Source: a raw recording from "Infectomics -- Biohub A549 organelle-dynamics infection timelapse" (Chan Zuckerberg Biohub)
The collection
Live A549 human lung adenocarcinoma cells carrying fluorescent reporters are imaged in 3D over time on a light-sheet and label-free microscope, with or without virus, to record organelle dynamics during infection. With this marker, 30 fields were exposed to Zika virus (MOI 5) and 6 were uninfected controls. Fields of one well can overlap, so they are not independent replicates.

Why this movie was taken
It is one of the Zika virus fields (MOI 5); nobody chose it for what it shows, and it may be uneventful. Left: fluorescence, green = G3BP1 (cytosolic; gathers in stress granules), magenta = pAL17, a viral infection reporter. From general knowledge, not the record, flavivirus sensors of this kind are anchored in the endoplasmic reticulum and move into the nucleus once cut by the viral protease. Right: label-free phase of the same field, one plane. 55 frames, 30 min apart, about 3 to 30 h after infection (taking the archive's 'hours post perturbation' as the first frame); 0.227 µm per pixel. Fluorescence is a projection that may not span the whole cell depth, shown at gamma 0.7 with fixed contrast; bright parts can saturate. Bleaching, drift and focus are uncorrected.

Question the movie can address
Do the distributions of G3BP1 and the reporter, and the cells' appearance, change over time after virus exposure, and in which cells?

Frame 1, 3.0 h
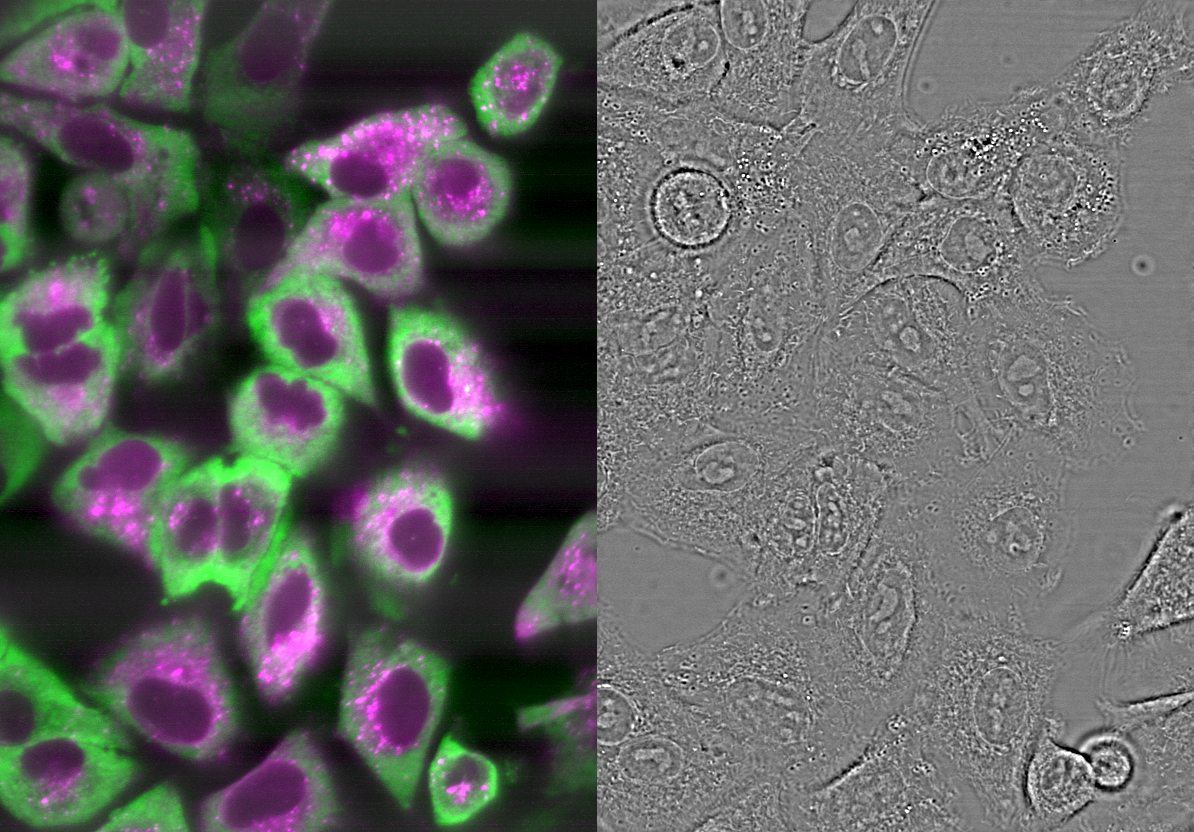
These A549 cells are at the starting point of a contest between viral replication and the host's translational stress response. G3BP1 is an RNA-binding protein that normally stays dispersed in the cytosol. When stress kinases such as PKR, which senses double-stranded RNA, stall translation, G3BP1 condenses with untranslated mRNA into stress granules. In other work, Zika virus often blunts this response, so infection need not produce granules. Zika replicates on ER membranes, where its NS2B-NS3 protease would cut pAL17 if the sensor works as expected, releasing the reporter to the nucleus.

At 3 h neither response is evident. G3BP1 fills the cytoplasm smoothly and is largely excluded from nuclei, with no clear granules, although its level differs greatly between neighbours, probably through uneven expression. The reporter lies in the cytoplasm, concentrated in patches and puncta beside the nucleus, which may be ER-derived, Golgi or lysosomal material. Nuclei hold only a weak, even reporter signal, which is a baseline and may include out-of-focus light.

In phase, most cells are spread and attached, with intact nuclei and nucleoli. A few are rounded, which could mean division or detachment. Early infection is therefore possible in any cell, but none can yet be called infected.

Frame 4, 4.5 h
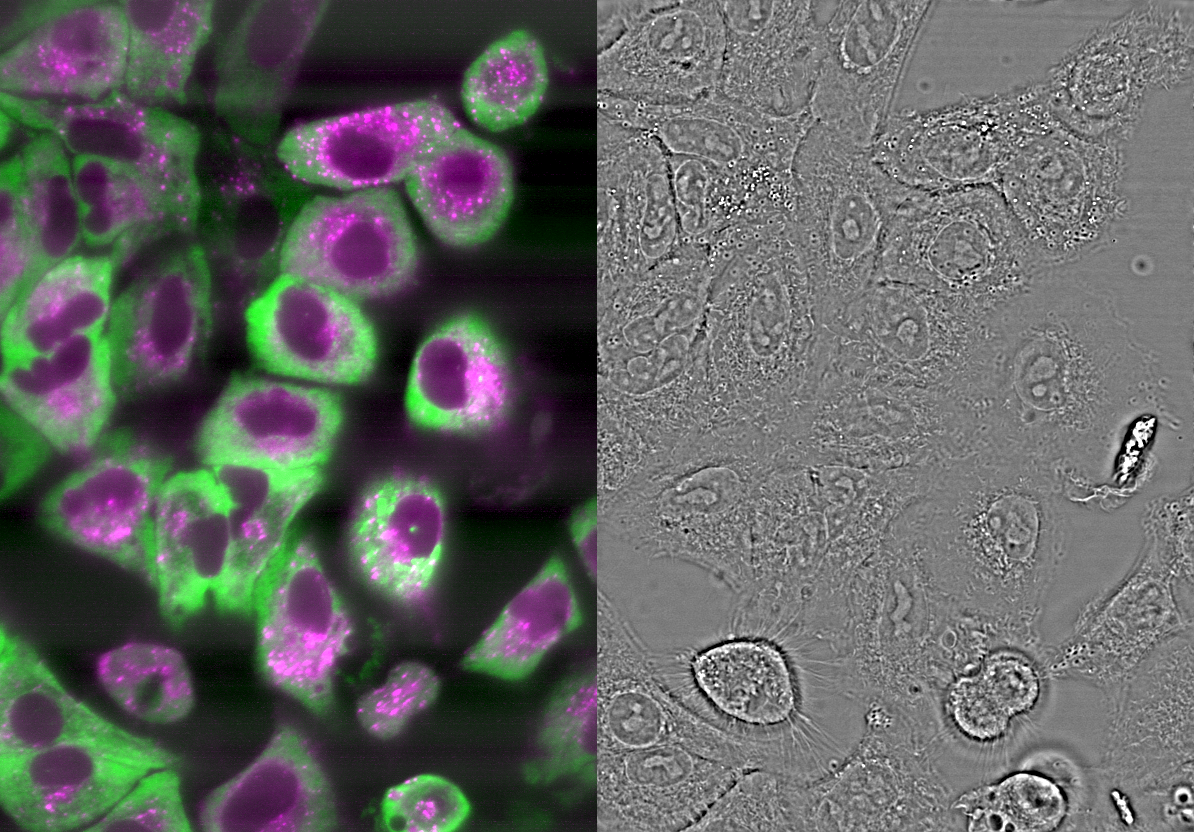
One cell has begun condensing its G3BP1. At 3.0 and 3.5 h the protein was mostly smooth in this isolated cell; by 4.0 h it had gathered into bright cytoplasmic clumps beside the nucleus, which persist at 4.5 h. Stress granule assembly, with stalled mRNAs joining G3BP1, is the likely process. PKR sensing viral RNA could drive it, but so could unrelated stress or aggregation of abundant reporter. A small nuclear spot, faint earlier, has also brightened; its nature is unclear. pAL17 remains outside this nucleus, so viral protease activity is not shown, and neighbours keep diffuse G3BP1.

Cell division continues despite virus exposure. The sphere among the left-hand cells at 3.0 h has become two spreading daughters, so its rounding was mitotic. Two previously flat lower cells round up by 4.5 h and lose their clear nuclear outlines: one retains retraction fibres and is probably in mitosis, while the other is pinched in the middle, consistent with cytokinesis.

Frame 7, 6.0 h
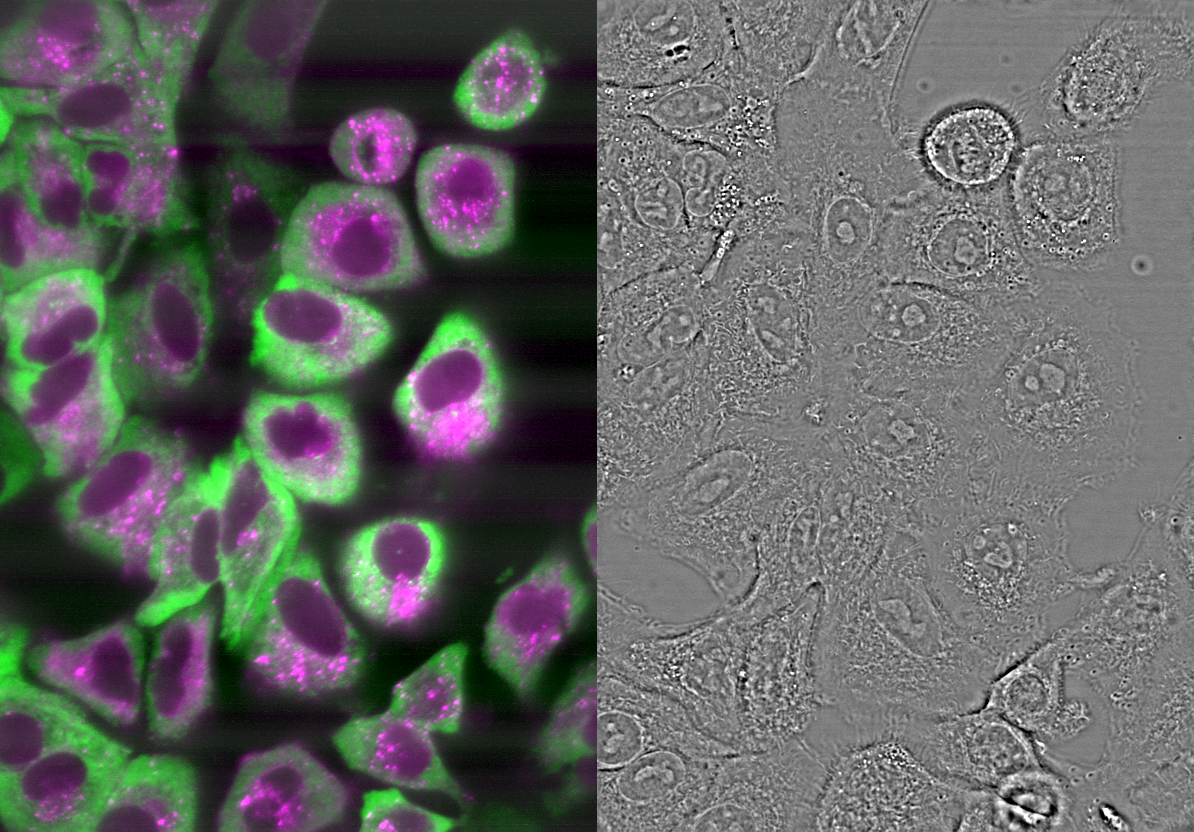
The isolated cell is undoing its G3BP1 condensation, so this was a transient response. Its coarse clumps are still present at 5.0 h, give way to finer puncta by 5.5 h, and are nearly all gone at 6.0 h, when G3BP1 is again mostly diffuse; the nuclear spot shrinks too. Reversibility favours stress granules over fixed reporter aggregates and suggests that translation restarted, releasing mRNA from the condensates. A brief stress that passed, or viral antagonism of granules, could both explain this. The cell remains spread, and pAL17 stays in a compact patch beside its nucleus, so infection is not shown.

The two rounded lower cells were both dividing: each has yielded a pair of daughters by 5.0 h, which flatten by 6.0 h. A reporter-rich upper cell has now rounded up, with a central bar largely excluding pAL17 that is probably its aligned chromosomes. No cell shows clear nuclear accumulation of pAL17.

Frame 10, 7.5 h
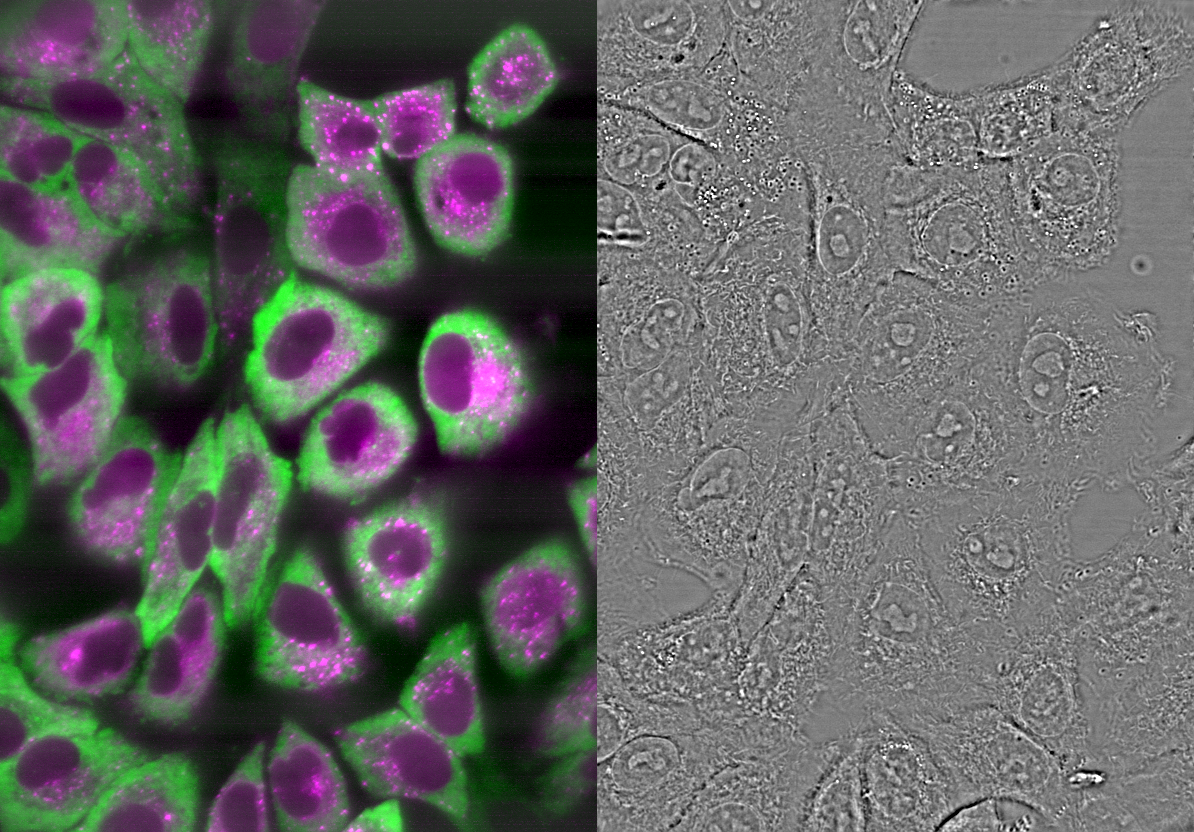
The dividing upper cell has completed mitosis, confirming that the central bar was its aligned chromosomes. It has split into two small rounded daughters by 6.5 h, which regain distinct nuclei by 7.0 h and flatten while still touching at 7.5 h. Both inherit pAL17, now in many bright cytoplasmic puncta, probably membrane compartments partitioned at division and redistributing as the cells spread. The virus-exposed population therefore still supports division.

The cell that had dissolved its G3BP1 clumps does not rebuild them, so its stress response remains over. Its compact pAL17 patch loosens into puncta around the nucleus, probably through organelle rearrangement rather than reporter release. In the reporter-rich cell above it, the patch swings from beneath the nucleus to its outer side, consistent with cell repolarisation.

Neither daughters nor neighbours gain a clear nuclear pAL17 signal, and G3BP1 stays mainly diffuse. Viral protease activity is still undetected, which does not exclude early infection.

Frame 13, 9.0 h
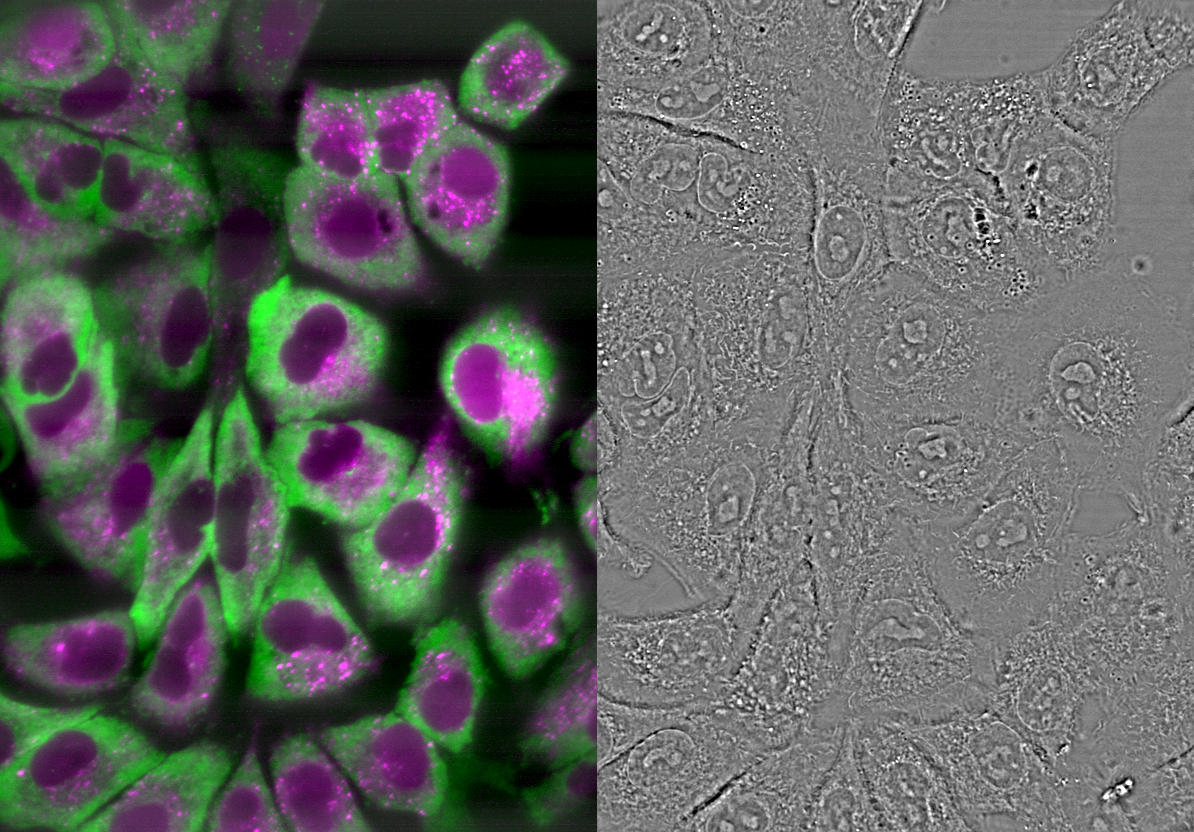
The reporter-rich cell is beginning to load pAL17 into its nucleus. Its nuclear signal reaches about 1.4 times its 7.5 h level by 9.0 h, and nearly twice that at 3.0 h, although the whole field darkens slightly at 8.5 h. The adjacent patch remains intense, so stray light could contribute, but early viral cleavage is plausible. The patch sweeps back around the nucleus, so this compartment is mobile. Most other nuclei stay dimmer than their cytoplasm.

No clear G3BP1 stress response accompanies this. The cell that earlier dissolved its clumps keeps G3BP1 largely diffuse and extends toward the reporter-rich cell, touching its neighbour on the other side by 9.0 h. pAL17 puncta enter the new extension, probably because membrane compartments are transported or carried along as the cell polarises. In a lower cell, the nucleus becomes kidney-shaped around a dense cluster of such puncta, consistent with cytoskeletal or organelle pressure.

The recent daughters flatten against their neighbours. The larger cell below them now has a dark-contrast body beside its nucleus that excludes both markers, possibly a vacuole or engulfed debris.

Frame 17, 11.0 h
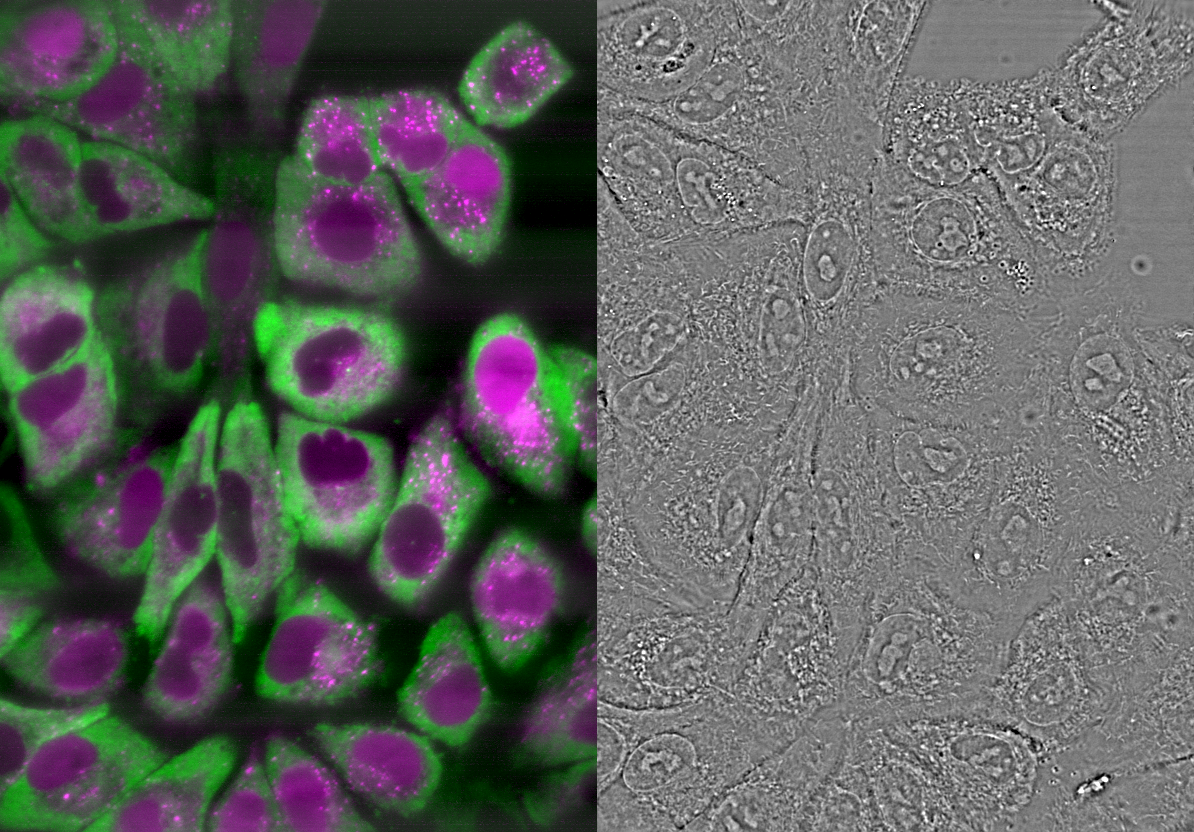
Reporter release is now visible in several cells, probably as NS2B-NS3 accumulates and cleaves pAL17. The clearest net shift is in the cell beside the upper daughters: its nucleus overtakes its cytoplasm by 9.5 h and is about 1.6 times brighter than it by 11.0 h, making it a strong infection candidate. The reporter-rich cell has the brightest nucleus of all, filling evenly through 11.0 h, including the side away from the patch. Stray light, the concern at 9.0 h, now explains this poorly, but its cytoplasm is equally bright, so high expression could contribute. A few lower cells also reach or pass parity by 11.0 h, whereas the central cells and the cell that earlier dissolved its clumps keep nuclei dimmer than their cytoplasm.

G3BP1 stays diffuse with no clear granules in both candidates, and their nuclear outlines and nucleoli remain intact. Viral suppression of granule assembly could explain that, as could replication hidden from PKR.

The dark-contrast body noted earlier is no longer evident by 11.0 h, and similar bodies appear only briefly next door, favouring transient vacuoles or focus changes.

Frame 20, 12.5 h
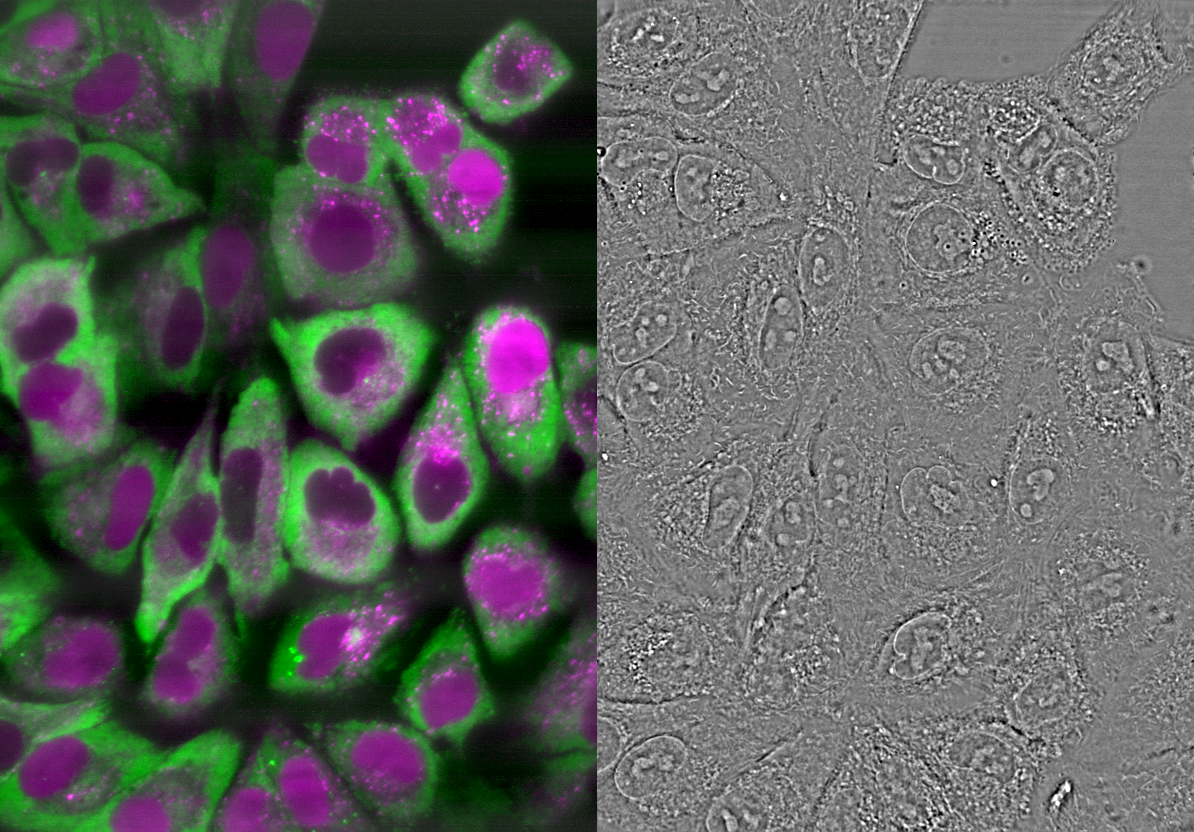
Reporter release spreads through the field, as expected if many cells were infected together and their proteases are now accumulating. About four in ten nuclei hold clearly more pAL17 than their cytoplasm, against almost none at 9.0 h; in uninfected fields nuclei stay dim at this time. The rise is gradual and strongest among the lower cells and in the two earlier candidates, while the central cells remain unchanged.

A second G3BP1 condensation begins in one of these lower cells, whose pAL17 puncta lie in a cluster against its indented nucleus. G3BP1 is smooth there through 12.0 h, then forms a few bright clumps on the opposite side of the nucleus by 12.5 h, so assembly took no more than about 30 min. That speed fits stress granules forming as translation stalls. Its nuclear pAL17 has doubled since 9.0 h and now exceeds the cytoplasm, so release and granule formation coincide here, though a viral trigger is not proven. The cell also narrows, so contraction stress is an alternative. A few smaller G3BP1 puncta appear in a cell at the bottom edge.

The two earlier candidates keep G3BP1 diffuse and nuclei intact.

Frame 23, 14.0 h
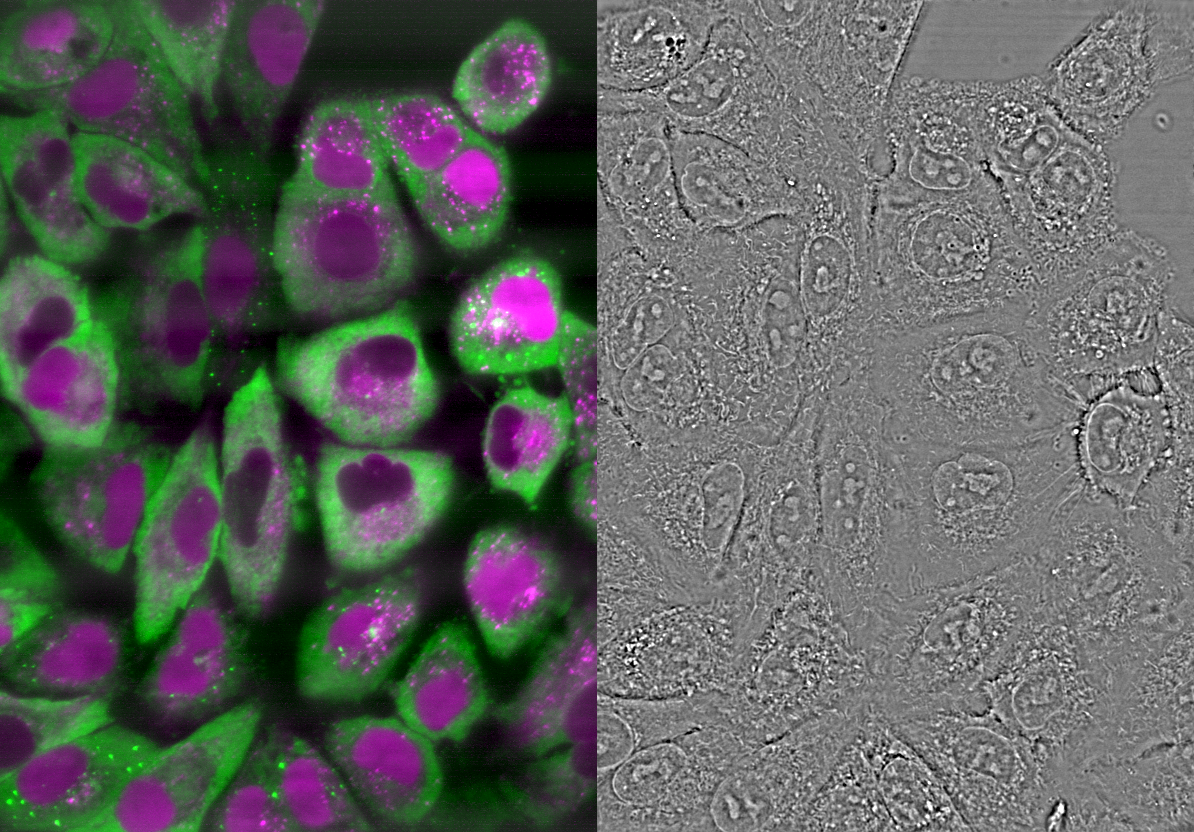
The strongest infection candidate now mounts a G3BP1 response. With its nucleus already loaded with pAL17, the reporter-rich cell forms many G3BP1 puncta by 13.0 h, then shortens and rounds by 13.5 h; at 14.0 h the puncta remain, somewhat finer. Release came hours earlier, which fits viral RNA eventually activating PKR, although stress linked to contraction is also possible. Small round puncta could instead be RNase L-dependent bodies, which also contain G3BP1 and are what A549 cells form after double-stranded RNA (PMC7008361).

Puncta are not confined to that cell. They multiply in a bottom-left cell and appear in a weakly expressing upper cell, both with nuclei moderately brighter than their cytoplasm, while the lower cell's clumps shrink by 14.0 h, making its response largely reversible. The second infection candidate stays mostly diffuse. Reporter release continues to spread, and over half of the nuclei now outshine their cytoplasm.

The earlier clump-former, below the reporter-rich cell, retracts sharply from 13.5 h, leaving retraction fibres. Its nucleus remains intact and without a net pAL17 gain, so this is contraction, with mitotic entry or detachment still unproven.

